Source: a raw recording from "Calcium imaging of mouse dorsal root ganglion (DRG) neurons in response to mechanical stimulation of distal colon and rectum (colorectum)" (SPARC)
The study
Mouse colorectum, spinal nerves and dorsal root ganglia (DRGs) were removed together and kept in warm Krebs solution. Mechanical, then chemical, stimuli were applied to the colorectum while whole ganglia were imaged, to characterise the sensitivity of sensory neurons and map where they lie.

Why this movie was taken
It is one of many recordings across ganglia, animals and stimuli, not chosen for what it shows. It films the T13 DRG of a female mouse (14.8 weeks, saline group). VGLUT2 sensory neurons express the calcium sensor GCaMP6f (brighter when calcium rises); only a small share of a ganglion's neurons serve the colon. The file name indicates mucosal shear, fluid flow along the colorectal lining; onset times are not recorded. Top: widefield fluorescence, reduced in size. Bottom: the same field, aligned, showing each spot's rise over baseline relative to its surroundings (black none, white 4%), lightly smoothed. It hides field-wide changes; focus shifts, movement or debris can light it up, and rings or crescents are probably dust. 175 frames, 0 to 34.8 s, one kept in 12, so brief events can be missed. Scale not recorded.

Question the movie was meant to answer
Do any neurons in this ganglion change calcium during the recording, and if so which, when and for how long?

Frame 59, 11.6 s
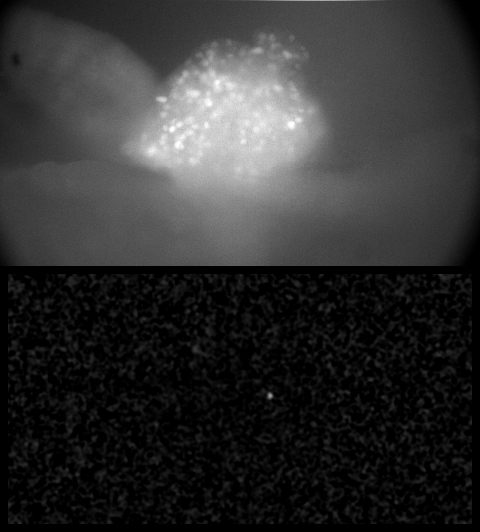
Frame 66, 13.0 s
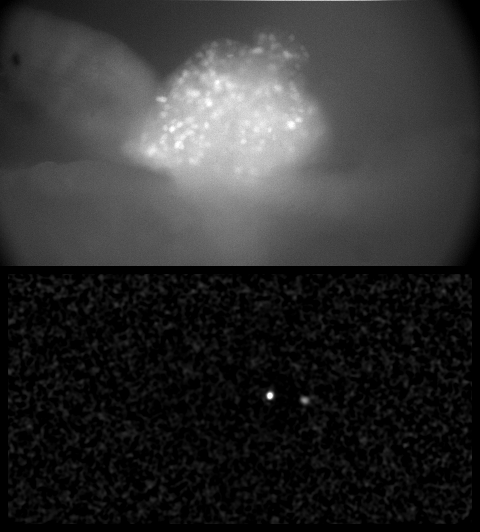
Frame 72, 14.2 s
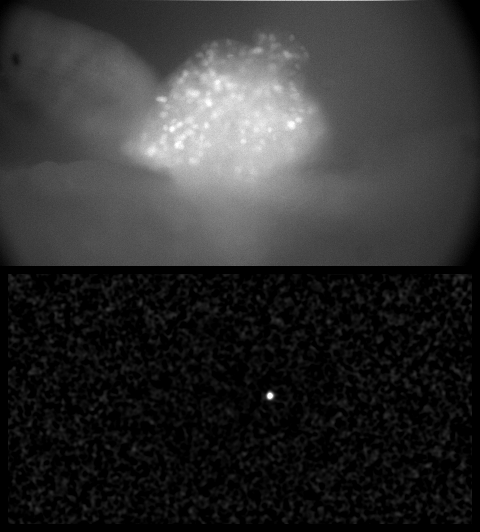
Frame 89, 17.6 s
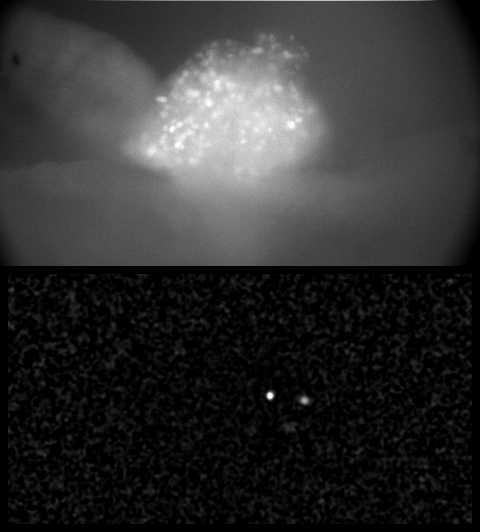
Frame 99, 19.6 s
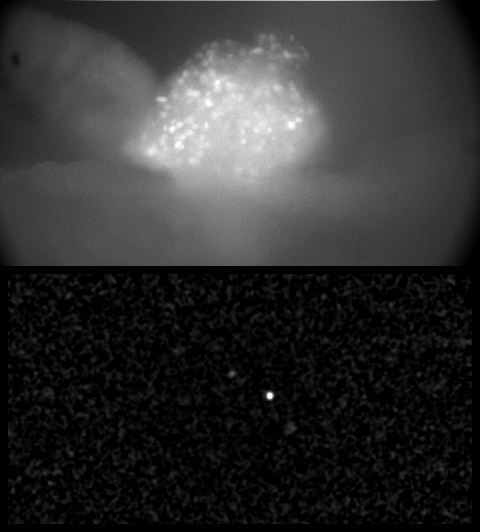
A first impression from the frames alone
One soma holds a flat calcium plateau for about 15 s, then stops in stages (fall, partial recovery, final decay). Seen: this cell has a single long episode. It builds from about 11.2 s to the display limit by about 12.4 s, holds to about 27.5 s, falls until about 29.4 s, partly recovers by 30 s and is a trace by 34 s. The notes record a flat raw plateau of 6-7%, so the display limit does not create the flatness. Established: somatic GCaMP6f usually falls within seconds once spikes stop, so a flat plateau needs continued calcium entry. Inference: the even level and staged ending suggest a steady spike rate that fails and briefly restarts, as in a slowly adapting afferent under steady flow or an intrinsic firing state. It is the only strong source with one sustained bout, so it is the best candidate here for a stimulus-locked response, although onset time is unknown and the site also lights up in at least one other recording.

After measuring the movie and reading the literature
One sensory neuron stays switched on ~20 seconds
One nerve cell in a mouse sensory ganglion raised its calcium for about 20 seconds and then fell in steps; in the only other flow recording where the cell could be seen it stayed silent, and in a third recording it was active before any stimulus, so a response to flow is not established.

First, what counts against the proposed response: the cell is silent in the one other shear recording where it could be seen (lyr0_3; responds in 1 of 2), and in lyr0_2 it is active before any distension movement. The deciding tests (stimulation log, full-rate trace, nerve block, repeats) could not be run.

The episode itself is real. In the raw images a compact neuron rises from about 10.3 s, stands 9-10% above its surroundings by 12.4 s, stays nearly level until 24-25 s, falls to 4.4% near 29.4 s, recovers to 5.4%, then decays. Focus, movement, background, clipping and display scaling do not explain it. The fall begins earlier than the first reader said, and the single brief recovery is only modestly supported (p = 0.017).

Continued calcium entry is a well-supported inference. The same neuron falls with a time constant of 2.55 s in lyr0_2 and 2.53 s at the end here, so a level held over 12 s must be maintained. From 25 to 31 s it falls more slowly than that, so entry waned before it ended. Whether spikes carry it is untested; frames kept one in 12 cannot show fast spikes. Earlier work from this group shows that firing at 8 Hz merges into a raised level.

For a mechanical clock I used the tissue beside the ganglion, which jolts in opposite directions about 22 s apart in 3 of 3 shear recordings. I infer flow valves. The clock is clear in lyr0_3 but weak here: the 9.6 s jolt is singled out only by the lag borrowed from lyr0_3. On it, the neuron starts 0.7 s after the first jolt, and its last decay is fitted slightly before the second. Random timing gives this in 0.2% of cases before allowing for six active sites and windows chosen afterwards. One further cell in lyr0_3 rises soon after its jolt but does not stop at the second. In lyr0_2 this neuron's fall begins with the first distension movement, a coincidence that spontaneous firing does not predict.

Long bouts are common here: 17 of 30 cell-recordings peaking at 3% or more last 7 s or longer, with start times that differ between runs of the same stimulus. I therefore favour an ongoing or intrinsic bout (55%) over a flow response on some trials (35%). This concerns one cell in one ganglion of one mouse.

The nearest paper opened, PMC11017743, already reports spontaneous calcium activity in sensory ganglia. The source text reports no such plateau; its figures were not available. The practical gain is a possible way to time the shear stimulus from tissue jolts, which needs checking against the stimulation log.

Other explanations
1. Flow-locked slowly adapting response, including one that occurs on some trials only (about 35%). Against: the cell is silent in the one other valid shear movie (1 of 2 respond); it is active before distension in lyr0_2; the fall begins at 25 s, before the inferred flow end. For: the tissue lobe left of the ganglion jolts one way and then the opposite way 22.0-22.2 s apart in 3 of 3 shear movies: 9.6/31.6 s here, 5.0/27.0 s in lyr0_3, 4.6/26.8 s in lyr2_3 (p < 0.0005, < 0.0005, 0.01). I infer valve opening and closing. This clock is secure only in lyr0_3. In the main movie no jolt passes the spike threshold in the 15-frame-median test, and without the 22 s lag borrowed from lyr0_3 a pair at 19.8/31.6 s scores equally (7.2). If 9.6 s is right, the cell starts 0.7 s later, and its last decay is fitted at 31.25 s (31.05-31.56), slightly before the 31.6 s jolt, which a consequence of flow stopping should not be. Random timing gives the joint match with p = 0.002, before allowing for 6 active sites in this movie and windows chosen afterwards. 
Other cells: of 17 active sites in three shear movies, none but this one has its main bout both start and stop near the jolts. One more, x 276, y 143 in lyr0_3, rises by about 2% within 2 s of the jolt and 3.3% by 2-6 s, but stays up after the second jolt: weak support for a flow response in another cell. 
In lyr0_2 this cell's fall starts at 5.05 s (4.75-5.15), with the first distension movement at 5.0 s: a second coincidence with a mechanical event, of the opposite sign, that spontaneous firing does not predict.
2. Calcium rise without spikes, such as store release or steady depolarisation (about 8%). Untested.
3. Focus, movement, clipping or display artefact (under 2%): checks.

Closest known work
Nearest: PMC11017743 (opened, passages): spontaneous calcium activity in lumbar ganglia of living mice with GCaMP6s, about 10% of neurons in controls, more when inflamed, mostly blocked by lidocaine on the nerve. Same kind of activity; differs in ganglion, indicator and live animal. What is left as new is only the case: a T13 ganglion ex vivo, one cell, a level plateau with a waning end.
PMC6513768 (opened, passages): same group and method, lumbosacral ganglia. Single spikes resolved up to 4 Hz, merging into a raised level at 8 Hz, as a smooth plateau would need. Electrical drive; no sustained shear bout in the passages read.
PMC7991386 (opened): source paper; shear responses as low-rate separable spikes.
PMC6288476 (opened, passages): mucosal afferents are generally silent at rest and give a brief burst to stroking; neither a 20 s response nor activity before stimulation fits that simply.
PMC9522796 (opened, passages): explanted trigeminal ganglia; under 2% of adult neurons spontaneously active.
PMC12140901 (abstract opening only): clustered firing of adjacent neurons after nerve injury; different.

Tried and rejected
Lyr0 and lyr1 shear movies as simultaneous focal planes: flank-cell traces correlate only 0.30 and the jolts differ by 4.6 s, so they are separate runs. Slow ganglion drift as a flow marker: similar in all three shear movies, breakpoints scattered 6-14 s. Dip as ring contamination: ring flat, dip in the core. One exponential for the whole fall: rms 0.72 against noise 0.44. Ripple: residual scatter of the plateau after a cubic fit is 0.465 against noise 0.445, so none beyond the slow sag; the flank cell's transients are resolved by the same measure, so slow modulation of that size would have shown. Not run: full-rate trace, stimulation log, other mice or ganglia.

